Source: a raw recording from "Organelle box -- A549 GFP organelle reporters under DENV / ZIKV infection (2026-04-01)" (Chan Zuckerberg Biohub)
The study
Live A549 human lung adenocarcinoma cells, each well carrying one GFP-tagged organelle marker (SEC61B, TOMM20, EEA1 or CLTA), were imaged in 3D every 6 h on a spinning-disk confocal, in uninfected, dengue-virus and Zika-virus wells.

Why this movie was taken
It is one of 18 CLTA fields from the dengue wells (D3, D4), collected for comparison with Zika and uninfected fields; it was not chosen for what it shows. This field is from well D4. Left panel: GFP-tagged CLTA, a marker for clathrin-coated vesicles, in grey, as a maximum projection that may not span the whole cell depth; gamma 0.7, and the brightest parts can saturate. Right panel: label-free phase of the same field, one plane, reconstructed from brightfield. Scale 0.352 µm per pixel. Four frames, at 0, 6, 12 and 18 h after the first; filming began a few hours after virus was added, exact delay and dose not given. No channel reports which cells are infected. Cells can move, divide or detach unseen between frames. Contrast is fixed; bleaching, drift and focus are not corrected.

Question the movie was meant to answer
In a well given dengue virus, do the distribution or brightness of the CLTA signal, or the cells' appearance in phase, change over 18 h, and if so how?

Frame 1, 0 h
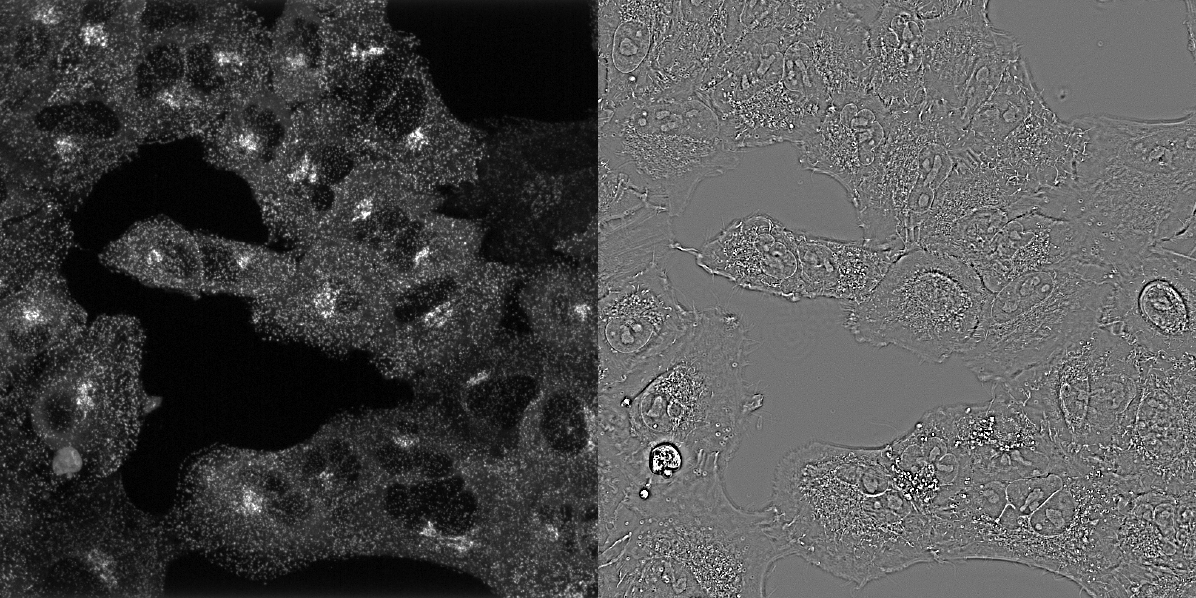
These A549 lung epithelial cells sort membrane cargo with clathrin, whose light chain A carries the GFP. From other work, clathrin coats bud vesicles at the plasma membrane for endocytosis, and at the trans-Golgi network (TGN) and endosomes for internal sorting. Both pools appear here: fine puncta are scattered across each cell out to its free edges, probably mostly surface pits and vesicles, and a bright cluster sits beside most nuclei, probably the TGN with nearby endosomes. Nuclei exclude the marker, and the haze between puncta is probably unassembled clathrin plus blurred coats.

Dengue virus commonly enters through clathrin-coated pits, replicates on ER membranes and leaves through the Golgi, so infection could alter either pool. Entry may already have begun before filming, so this is an early reference, not an uninfected baseline.

The sheet looks largely healthy. Cells are spread and joined into islands around open gaps, with clear nuclei and nucleoli in phase. One small, round, refractile body with diffuse CLTA signal lies on a spread cell and is probably a dying cell or its remnant; one such body cannot be blamed on virus. CLTA brightness differs between neighbours, with a very dim cell at the right-hand island's edge, probably reflecting unequal expression. Nothing yet identifies infected cells.

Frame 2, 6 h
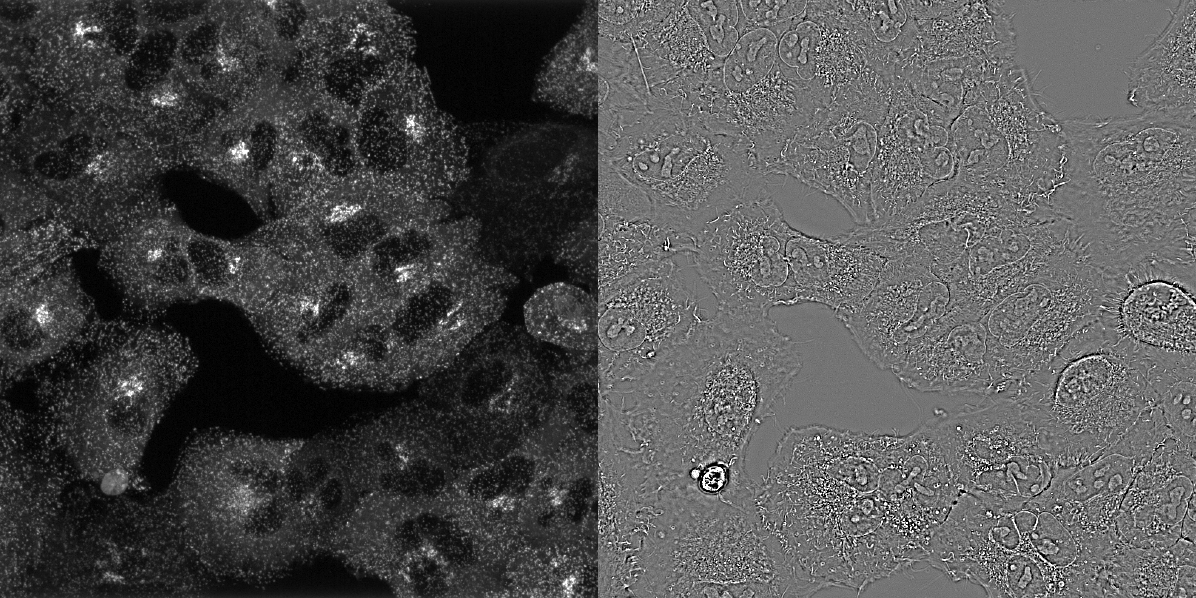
The islands are spreading into the open spaces and joining up, so over these 6 h the epithelial cells still migrate and hold contacts. The two-cell bridge has flattened and broadened, and the open area around it has fallen by about half. The cell on the left has advanced by roughly 18 µm, nucleus and puncta-filled margin together, and the round refractile body has moved about as far with it, so it probably adheres to that cell. Crawling probably drives most of this closure; growth may add to it.

The clathrin system keeps its layout: puncta still reach the free edges and most nuclei keep a bright cluster beside them, so neither pool has collapsed. The haze, including that in the bridge cells, is essentially unchanged, so unassembled clathrin has not visibly risen. The dim cell stays dim, which supports unequal expression.

At the right-hand edge, where a cell had a thick, domed centre at 0 h, a cell has now rounded up on fine retraction fibres. Smooth CLTA haze replaces the dark nuclear shadow, and a bright cluster persists beside it. It is probably in mitosis, the haze perhaps being clathrin on the spindle, though early detachment would also fit. Nothing here points specifically to dengue infection.

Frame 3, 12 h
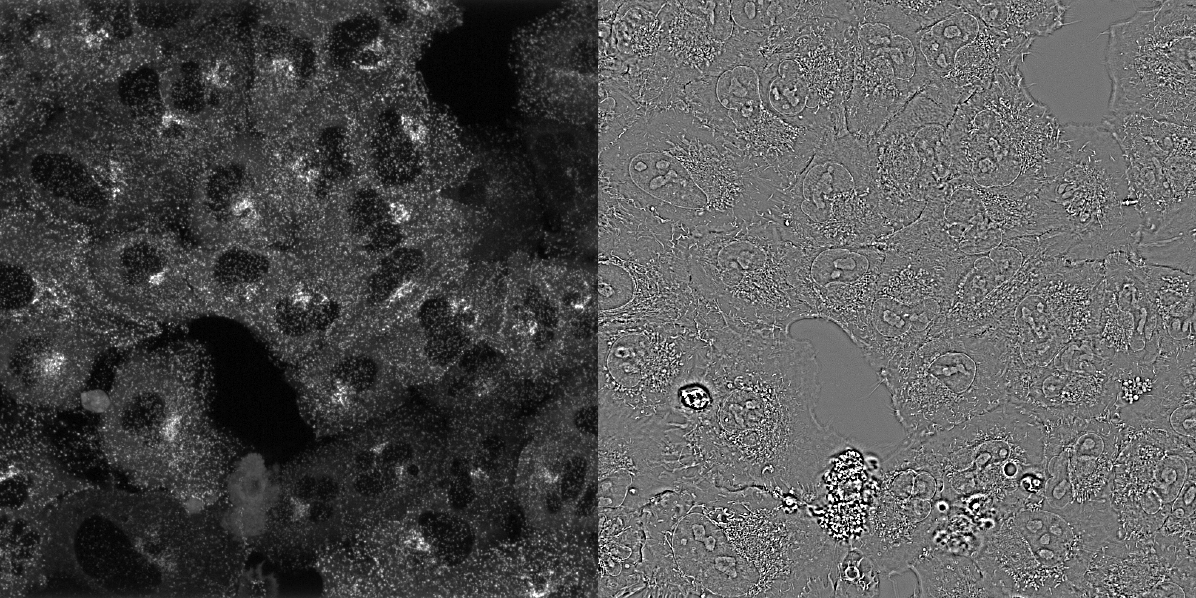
Death has now appeared among the spreading cells. Beside the shrunken gap, where a spread cell lay at 6 h, phase shows a compact, heavily blebbed mass whose CLTA is a diffuse glow without puncta or a perinuclear cluster. This is probably that cell dying, perhaps by apoptosis, its clathrin organisation lost as it collapsed. A second cluster of refractile fragments nearby carries little CLTA signal, perhaps from a low expresser or lying outside the projection. Dengue can kill cells, but spontaneous death or light damage would look similar.

The survivors keep closing the sheet: the upper gap has sealed and the lower has narrowed. Both CLTA pools persist, with puncta to the margins and clusters beside most nuclei, so no general clathrin change accompanies these deaths.

The rounded right-hand cell is no longer there; flattened cells occupy that area. This fits completed division and respreading, weakening the detachment idea, but its fate cannot be traced across 6 h.

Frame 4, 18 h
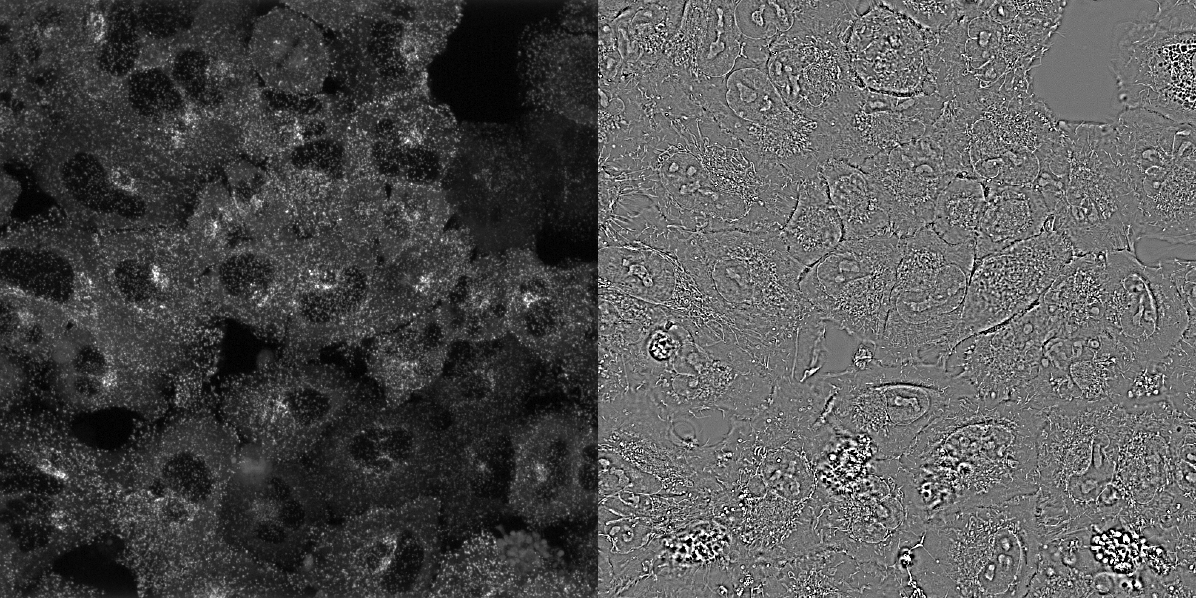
The sheet has almost finished closing while more cells appear to be dying. The lower gap has shrunk to a small opening, but small bare patches have opened near it and at the left and right edges, so contacts are still being rearranged. The blebbed mass persists in phase; its diffuse CLTA glow covers about half its former area but is no dimmer there, so the remnant may be breaking up or lifting out of the projection. Two new refractile masses lie near the bottom edge, one with rounded, diffusely glowing blebs and one almost without CLTA signal. The upper-right cell is packed with coarse, dark-centred inclusions, probably vacuoles; its CLTA is dimmer and no perinuclear cluster is recognisable, suggesting stress or early death. Another refractile cluster overlies a spread cell, which could be engulfing it.

Near the top, a rounded cell is in mitosis, probably metaphase: two hazy CLTA patches flank a dark bar, as expected for clathrin on the two half-spindles beside the chromosome plate. Clathrin, including CLTA, is known to bind the spindle and stabilise kinetochore fibres (PMC2994903).

Across the survivors, the perinuclear clusters are now looser and dimmer: the brightest are about 25% weaker than at 12 h and 40% weaker than at 0 h. Puncta and mean cell brightness have changed little, so clathrin may be dispersing from the TGN and endosomes; simple bleaching fits less well. Crowding or focus could contribute, and nothing here ties this or the deaths to dengue.

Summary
A549 cells use clathrin to bud cargo vesicles at the plasma membrane and to sort cargo at the TGN and endosomes. CLTA puncta across each cell and the bright cluster beside most nuclei probably show these two pools.

At 0 h the cells formed islands around open gaps, with one round refractile body on a spread cell. By 6 h the islands had spread and begun to join, probably mainly by crawling, and one rounded cell near the right edge was probably in mitosis. By 12 h the upper gap had sealed, but a blebbed, probably dying cell had lost its CLTA puncta and perinuclear cluster, and other fragments lay nearby. By 18 h the lower gap was nearly closed, new refractile masses and small bare patches had appeared, and the upper-right cell had filled with probable vacuoles. A rounded cell near the top carried CLTA on both sides of a dark chromosome plate, so some cells kept cycling. Most survivors kept both pools, but the perinuclear clusters had become weaker.

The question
This movie answers partly. Spread cells keep their CLTA layout at 0, 6, 12 and 18 h, and puncta and mean brightness hardly change. The brightest perinuclear clusters, however, lose about 40% of their signal over 18 h. They fall by 34% and 41% in two other dengue fields, and by 18% to 36% in three uninfected fields, so part of the decline occurs without virus. At 18 h the clusters are weaker in all three dengue fields than in any of the three uninfected ones, but with two wells per condition this is only suggestive. Stronger losses are confined to individual cells: the collapsed cell at 12 h and the vacuolated upper-right cell at 18 h.

In phase, the sheet closes while refractile, probably dying cells accumulate at 12 and 18 h. Strongly refractile material rises from about 2% to 6% of the cell area. It reaches 4% to 6% in the two other dengue fields and 1% to 3% in the uninfected ones, although it also includes some living granular cells. Uninfected sheets also close, and one holds a cell full of refractile granules at 18 h. The excess fits a dengue effect, but no infection marker links it to infected cells.

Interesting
1. The round refractile body moves about 20 to 30 µm between frames, first along with a spread cell and then to a seam between cells. Its CLTA glow is steady to 6 h, weaker at 12 h, and only faint in a granular body, probably the same one, at 18 h. A neighbour may have engulfed and be digesting it; leakage or focus could also explain this. Low to moderate confidence. Test with full z-stacks, a membrane label, a lysosomal dye and frequent imaging.

2. The upper-right cell has ordinary phase texture at 12 h but is packed with coarse, probably vacuolar inclusions at 18 h, while still spread. This could be a vacuolating death route distinct from the blebbing collapse; Zika virus causes paraptosis-like vacuolation in human myoblasts (PMC7508361). The change is clear, its meaning uncertain. Test with dengue NS3 or envelope staining, ER and lysosome markers, and caspase and membrane-integrity dyes.

3. The perinuclear clusters weaken while the puncta hold. Dengue and Zika infection can expand or disperse the Golgi in other cell lines (PMC8648732, seen at 48 h), but uninfected clusters weaken here too. Low to moderate confidence for a viral share. Test with TGN and endosome markers and viral staining, comparing single cells at matched density.

4. The lower island holds closely apposed nuclear profiles at 0 and 6 h, possibly multinucleate or lobed cells from failed division or fusion. An uninfected field also contains a cell with several clustered nuclei, so this need not be viral. Low confidence, because boundaries are unclear. Test with membrane and DNA labels.

